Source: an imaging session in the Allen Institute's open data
# Three beats per picture: inhibitory neurons ring in the visual cortex of a resting mouse

When this mouse ran, the inhibitory neurons of its primary visual cortex answered each flashed picture with one broad wave of activity. When it stood still, they answered with three beats. The first came with the picture and the second peaked just after it vanished. The third came about 0.3 s into the blank that followed, when nothing on the screen had changed. Flash after flash, the beats joined into a rhythm near 4 Hz that ran through the upper 300 µm of cortex.

It looks like a cortex idling, yet the mouse caught picture changes about as often with it as without it. The rhythm was no clock either, for it stopped as soon as one picture was left out. Nearly half of the cells then began to climb, as though the flashes had been holding them down.

## The circuit and the experiment

Cortical inhibition comes from several families of interneurons. As known from other work, parvalbumin (PV) cells inhibit the cell bodies of excitatory neurons, and somatostatin (SST) cells inhibit their dendrites. VIP cells mainly inhibit SST cells and are strongly driven by arousal. Neurogliaform cells and their relatives supply much of the inhibition in layer 1. In this mouse, a four-month-old male, the calcium indicator jGCaMP8s was targeted to all inhibitory neurons. The families were therefore seen together but cannot be told apart, and every assignment of a cell type below is a guess.

The account rests on 581 cells in eight stacked planes, 40 to 305 µm deep, spanning roughly layers 1 to 3. Activity is given as ΔF/F, the percentage change from a cell's baseline fluorescence. Each plane was imaged 9.5 times a second, and pairs of planes took turns, so events shared across depths could be followed four times faster.

For an hour, one of eight natural pictures from the mouse's training set flashed for 0.25 s every 0.75 s, with grey in between. The mouse earned water by licking when the picture changed. It caught 140 of 196 changes (71%), with a median delay of 0.45 s. About 4% of flashes were omitted, and five minutes of plain grey came before and after the task. The mouse was still (under 1 cm/s) for 53% of flashes and ran (over 4 cm/s) for 28%. No pupil record was available.

The basic responses were ordinary. Flash-driven cells began to rise about 40 ms after picture onset, 76% of all cells distinguished among the pictures, and 83% were more active during running.

## The resting network rings

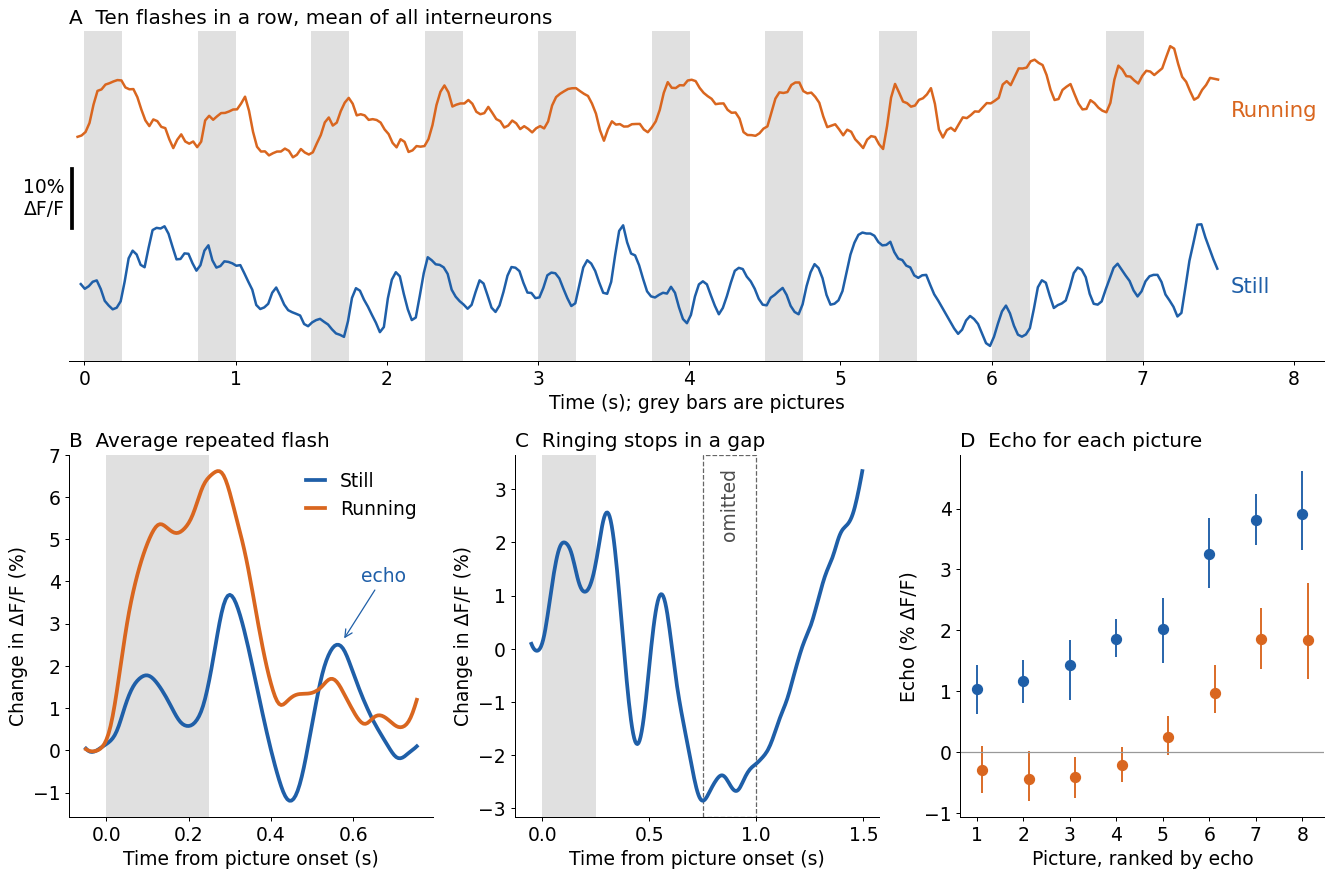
**Many interneurons, probably most, join a beat that has no stimulus of its own.** Panel A shows the strongest stretch of ringing beside a stretch of running, and panel B shows the averages. In the still mouse the population peaked 0.10, 0.30 and 0.56 s after picture onset. The first peak answers the picture's arrival. The second began at about 0.22 s, with the picture still on, so its departure can only have added to it. The third, which I call the echo, is the telling one.

The echo stood 2.4% ΔF/F above the troughs on either side (95% interval 2.1–2.7%, from 1,348 repeated flashes without licking). That made it at least as large as the resting response to the picture's onset. During running it shrank to 0.4%. It came and went from flash to flash, standing clear of background fluctuations on 42% of still flashes and 11% of running flashes.

A reliable echo appeared in 457 cells (79%), and in 74–91% of the cells at every depth. The two shallowest and two deepest planes, about 230 µm apart, had large and small echoes on the same flashes (correlation 0.63).

The surrounding mesh of inhibitory axons and dendrites, the neuropil, rang too, and some of its light leaks into each cell's signal. With all of that background subtracted, 49% of cells kept a reliable echo and only 3% showed an inverted one. The share taking part probably lies between a half and four fifths, although inferred spiking, a less sensitive measure, showed the echo in only a quarter. Brain movement is an unlikely source. The echo grew as the wheel grew quieter and shrank during licking. It also brightened every cell's uncorrected signal, whereas a shift of focus should dim some cells.

**The ringing needs a push from each picture, and some pictures push harder.** When a flash was omitted, the echo of the preceding picture arrived as usual, but no measurable fourth beat followed (−0.2%, interval −0.6 to 0.2%; panel C). Fast fluctuations in the neuropil fell to their grey-screen level within that one gap. Stillness alone did not produce the rhythm: in the still mouse, the cells' shared power at 3.5–5 Hz was nearly six times greater during the flashes than on plain grey.

The eight pictures evoked echoes ranging from 1.0% to 3.9% (panel D), and these differences repeated between the two halves of the hour (correlation 0.89). The three most effective pictures kept an echo of 1.0–1.9% even during running, while the other five lost theirs. Picture and behavioural state appear to add together in setting whether the network rebounds.

Other work has found that familiar stimuli evoke oscillations near 5 Hz in mouse visual cortex. A model with strengthened recurrent connections and weakened thalamic input reproduces them (Gao, Lim and Chubykin, 2021, Journal of Neuroscience). The ringing here is probably a heavily damped relative, in which a volley of activity is followed by a silent phase and then a rebound. This task may suit such a circuit unusually well, because the picture lasts one 4 Hz cycle and returns every three. The apparent frequency may therefore owe as much to the screen as to the brain. The rebound could arise in cortex or thalamus, and the echo could still be a delayed response to the picture's disappearance. With no unfamiliar pictures shown, the session cannot say whether the ringing was learned.

**Ringing did not measurably blind the mouse.** Oscillations at 3–5 Hz have been reported to reduce visual responses (Einstein and colleagues, 2017, Journal of Neuroscience). The rise to a repeated picture was smaller here at rest, about 1% against 5%, though running changes much besides the rhythm. The still mouse caught 75%, 71% and 71% of changes that followed weak, middling and strong echoes. These figures rest on 94 changes, so a cost of 25 percentage points could be hidden. Overall it caught 72% of changes when still and 74% when running. Stillness did bring more mistaken licks, on 21% of repeats against 7%, but echo size did not predict those either.

The interneurons told the pictures apart less sharply at rest. Their fresh rise at each flash identified a repeated picture on 54% of held-out flashes in the still mouse and 83% in the running mouse, where chance is one in eight. Accuracy at rest was somewhat lower after strong echoes than after weak ones (48% against 59%). A changed picture was identified on its very first flash 94% of the time. The cells' standing brightness named a repeated picture 99% of the time even in the blank before it, probably because calcium lingers from earlier flashes.

## A small, mostly superficial group prefers rest

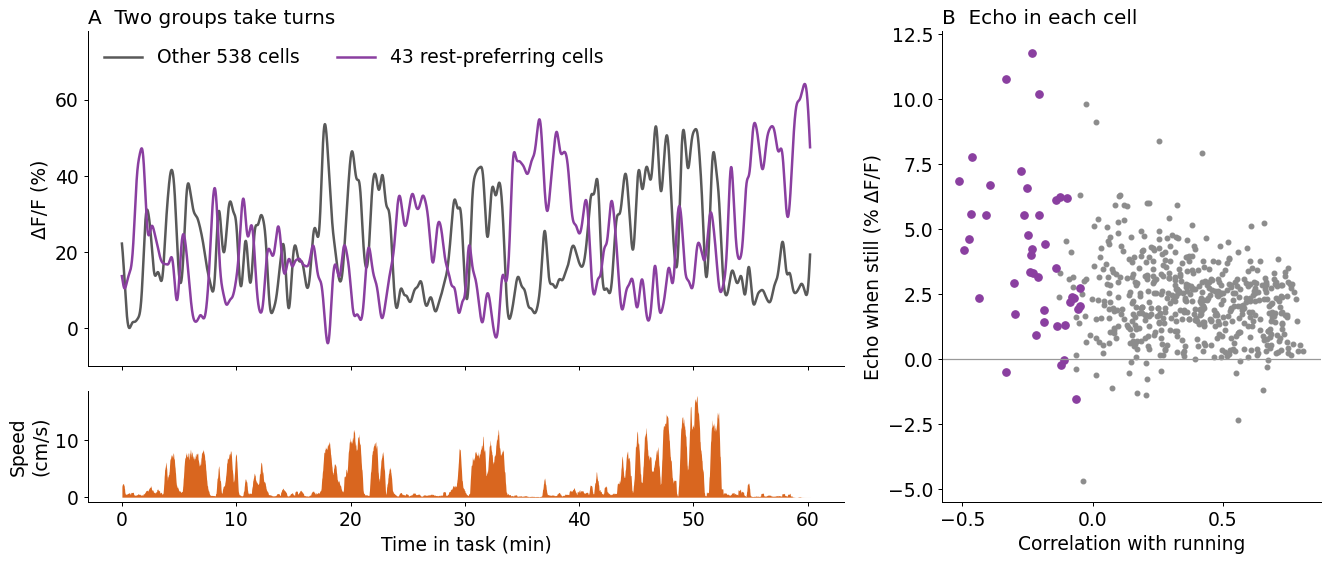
**Cells that running suppresses tend to have the strongest echoes.** Running brightened the typical interneuron by about 20%, but 43 cells (7%; chance would give about 15 cells) did the opposite. They took turns with the rest of the population over minutes (panel A). They made up 11% of cells at 40–160 µm and 4% of the deeper cells.

Their median echo was 3.5%, against 2.2% in other cells, and they supplied 11 of the 20 largest echoes (panel B). The neuropil around them rang no harder than elsewhere. Cells picked for their preference for rest in the first half hour also had the larger echoes in the second. Part of the advantage reflects their higher activity at rest: relative to their resting brightness, the contrast narrows to 2.8% against 2.1%. They look more like the end of a continuum than a separate class.

Stillness alone did not keep these cells active. They averaged 34% ΔF/F in the still mouse during the task, but only 10–18% in the still mouse on plain grey, near their 12% during running. High activity in this group preceded larger echoes in other cells, but mostly because both depended on the picture and on small wheel movements.

Bugeon and colleagues (2022, Nature) found that interneuron subtypes favouring resting, oscillatory states lock more tightly to the spontaneous oscillation and express more inhibitory acetylcholine receptors. Such subtypes included PV basket cells, some SST and neurogliaform cells, and putative layer 1 VIP cells. The group seen here may be of that kind, freed to follow the flashes when acetylcholine falls. Whether it helps to make the rhythm or merely follows it is unknown.

## What a missing picture uncovers

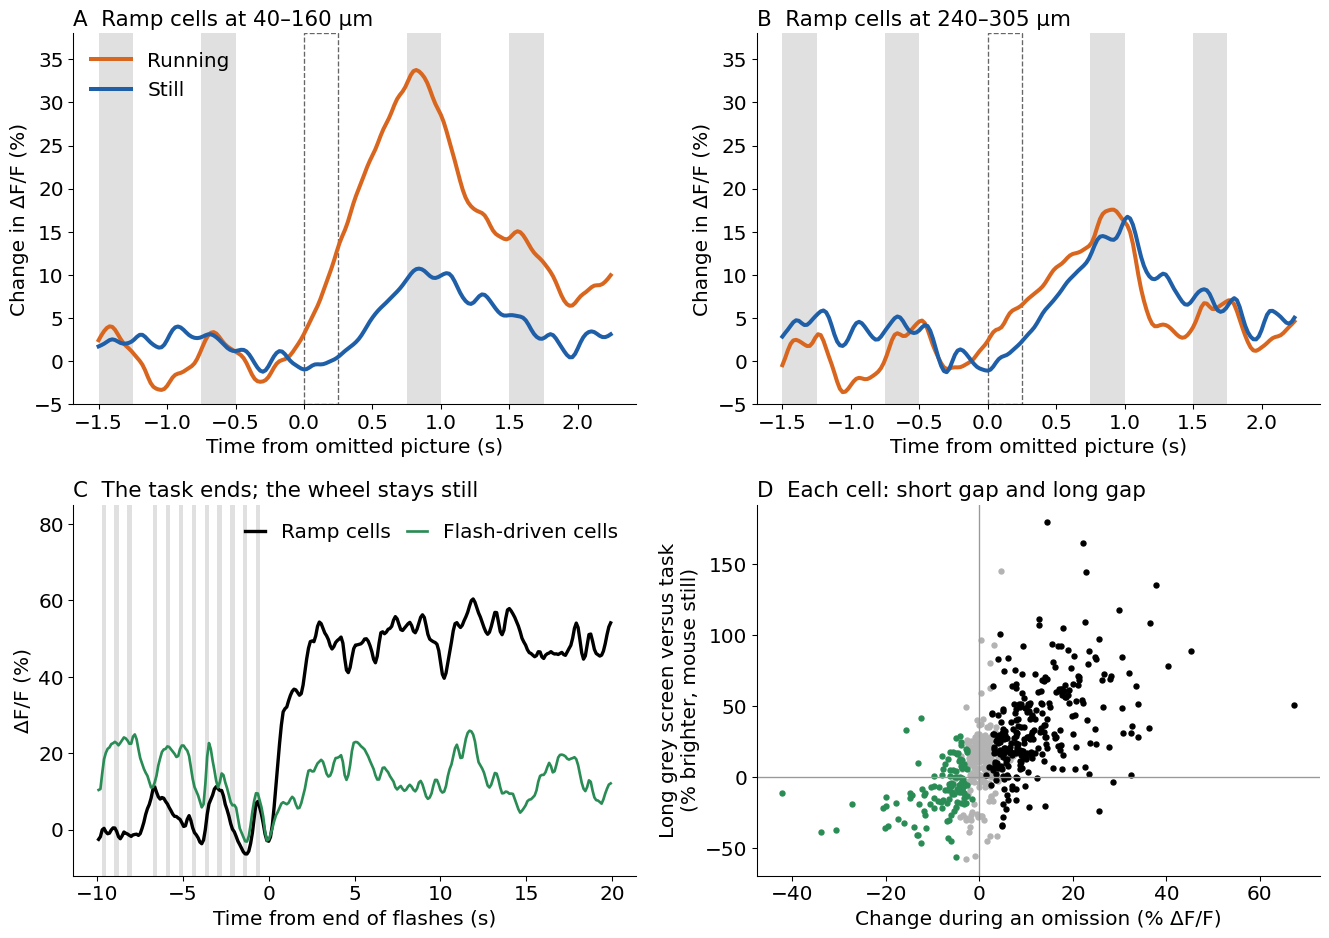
**Omission ramps depend on running near the surface, and much less at depth.** Across 171 omissions, 272 cells (47%) climbed during the gap. Another 117 (20%) sank for want of their picture. I call these flash-driven, although many other cells also rose briefly at each flash. Ramp cells made up 56% of the population at 40–160 µm and 37% at 240–305 µm.

The two depths behaved differently (panels A and B). Superficial ramp cells rose by 7% ΔF/F when the mouse was still and by 29% when it ran. Deep ramp cells rose by 11% and 13%. These sizes come from omissions other than those used to pick the cells, and the contrast survived full subtraction of the neuropil. Movement during the gap is not needed for a ramp, since ramps persisted with the wheel essentially motionless and no licking.

VIP cells are known to ramp during omissions of familiar pictures (Garrett and colleagues, 2020, eLife), and they are natural candidates for part of the superficial group. Arousal would supply their drive, and picture-evoked inhibition would hold that drive in check until a picture failed to come. But VIP cells are scarce in layer 1, and 59% of the cells at 40 µm ramped, so other families probably ramp too. The deep ramp cells, which climb about equally in both states, may draw on a different input. An omission response averaged over all interneurons would mix at least these two behaviours.

**The ramp looks like the start of a return to the grey-screen state.** The end of the task provided an omission that lasted five minutes. Ramp cells rose from 2% ΔF/F over the last 20 s of flashes to 49% within three seconds (panel C). The wheel did not move and the mouse did not lick. The cells then stayed high for the whole grey period, long after any particular flash could have been expected.

Comparing only still periods, 92% of ramp cells were brighter on this grey screen than in the last five minutes of the task, and the median ramp cell was 31% brighter. On the grey screen before the task, 85% were brighter than in the task's first five minutes, by a median of 20% (about 5% against the whole hour). Slow drift cannot easily produce both. Flash-driven cells were instead 8–10% dimmer on grey. Across all cells, the response to a brief omission predicted the preference for prolonged grey, with rank correlations of 0.72 before the task and 0.67 after it (panel D).

The simplest explanation is that the stream of pictures keeps almost half of these interneurons below their grey-screen activity, and a gap lets them recover. No prediction error is required. Superficial cells in the running mouse had already begun to climb about 0.2 s before the missing picture was due, which fits either recovery or timed anticipation. Ramps did not detectably depend on the time since the last omission. Electrical recordings in this task likewise show visual cortical firing ramping straight through the omitted moment (Nitzan and Buzsáki, 2025, Science Advances).

Two observations complicate this account. The final climb, a single event, reached about 20% in its first 0.75 s, whereas still omissions in the preceding minutes averaged only 4%. And the rest-preferring cells dimmed on grey much as they did during running. Arousal without movement may therefore have added to the grey-screen state. The suppression could also reflect being in the task as well as seeing the pictures.

## The picture after a gap passes for a change

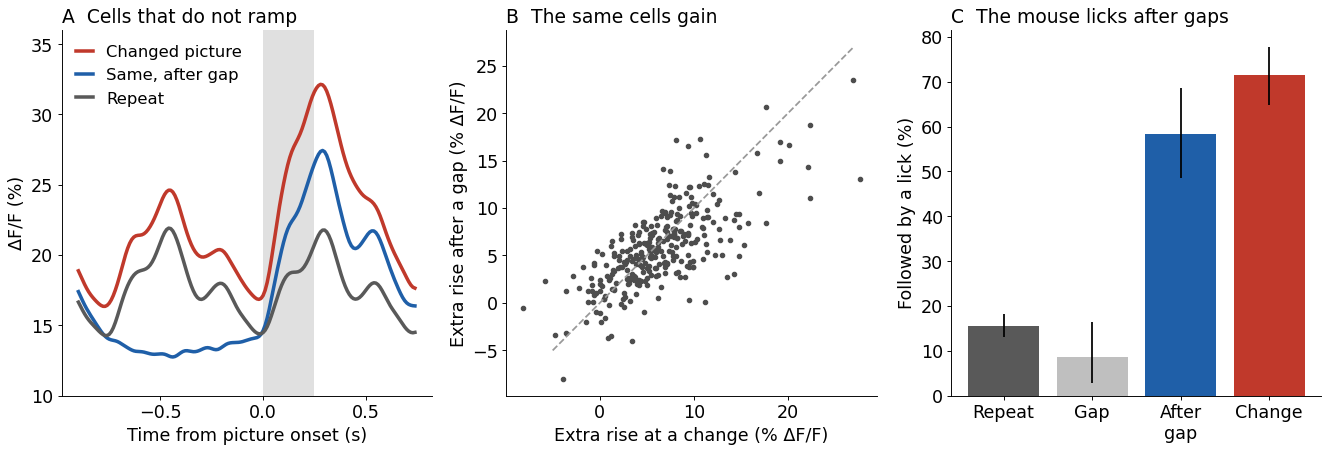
**Non-ramping interneurons and the mouse both treat a returning picture much like a changed one.** A change enlarged the response of 76% of all cells (56% with all neuropil subtracted). Among the 309 cells that did not ramp, a repeated picture raised ΔF/F by 4.3% and a changed picture by 11.1%. The same old picture, returning after one omission, raised it by 10.1% (panel A). Cells that gained most from a change also gained most from a gap (rank correlation 0.70; panel B), and this held among cells with similar ordinary responses. Ramp cells, already high after a gap, added only 2%, against 6% at a change.

The gap gives calcium extra time to decay, which flatters the returning picture in non-ramping cells. With decay taken into account, their drive was about 1.6–1.8 times that of a repeat for a change, and 1.3–1.7 times after a gap. So lengthening the blank from 0.5 to 1.25 s restored much, though not all, of the response. Adaptation also set in quickly. After missed changes, which brought no reward, most of the excess was gone by the next flash. Neither the number of preceding repeats nor the outcome of the previous change detectably altered the change response.

The mouse was fooled (panel C). When it had not licked recently, it licked after 15% of ordinary repeats and during only 9% of gaps. But it licked after 58% of returning pictures (52 of 89), approaching its 71% for real changes, and with a similar delay of 0.51 s. The excess remained when time since the last lick was matched. No change ever followed an omission, so the returning picture never signalled water.

A plausible mechanism is that the inputs carrying each picture weaken after one use and recover over a second or so. If the mouse licks whenever the cortical response is unusually large, it will detect changes and will also fall for gaps. The interneurons need not be what it reads out. Their fluorescence rose more on hits than on misses (9.7% against 7.4%), but their inferred spiking did not, and they also rose before mistaken licks. Preparation to move could account for the difference.

**The change response faded early in the hour, while the echo and ramps held.** Averaged over all cells, the rise at a change fell from 11.6% in the first 20 minutes to 8.0% in the last 20, a decline not explained by picture or running speed. Responses to repeats fell from 3.7% to 2.8%. The fall was already complete in the middle 20 minutes, when the mouse still caught 79% of changes. Its hit rate sagged only later, to 54% in the last ten minutes, so habituation fits better than waning thirst. The echo stayed between 2.1% and 3.0% in every ten-minute stretch, and the ramps showed no trend. The focus also drifted by about 4–10 µm, which may contribute, although a general loss of signal should have shrunk the echo and ramps too.

## What this adds up to

In this one mouse on one day, the flashes did more than excite the inhibitory network. They sustained a fifth of the cells, appeared to hold nearly half below their grey-screen level, and at rest made cells of both kinds rebound together. Running damped the rebound and quadrupled the climb of superficial cells in a gap. Two experiments would test the proposed mechanisms directly. Varying the length of the flash would show whether the echo follows the picture's onset or its disappearance, and irregular flash timing would show whether the ramps need any expectation at all.

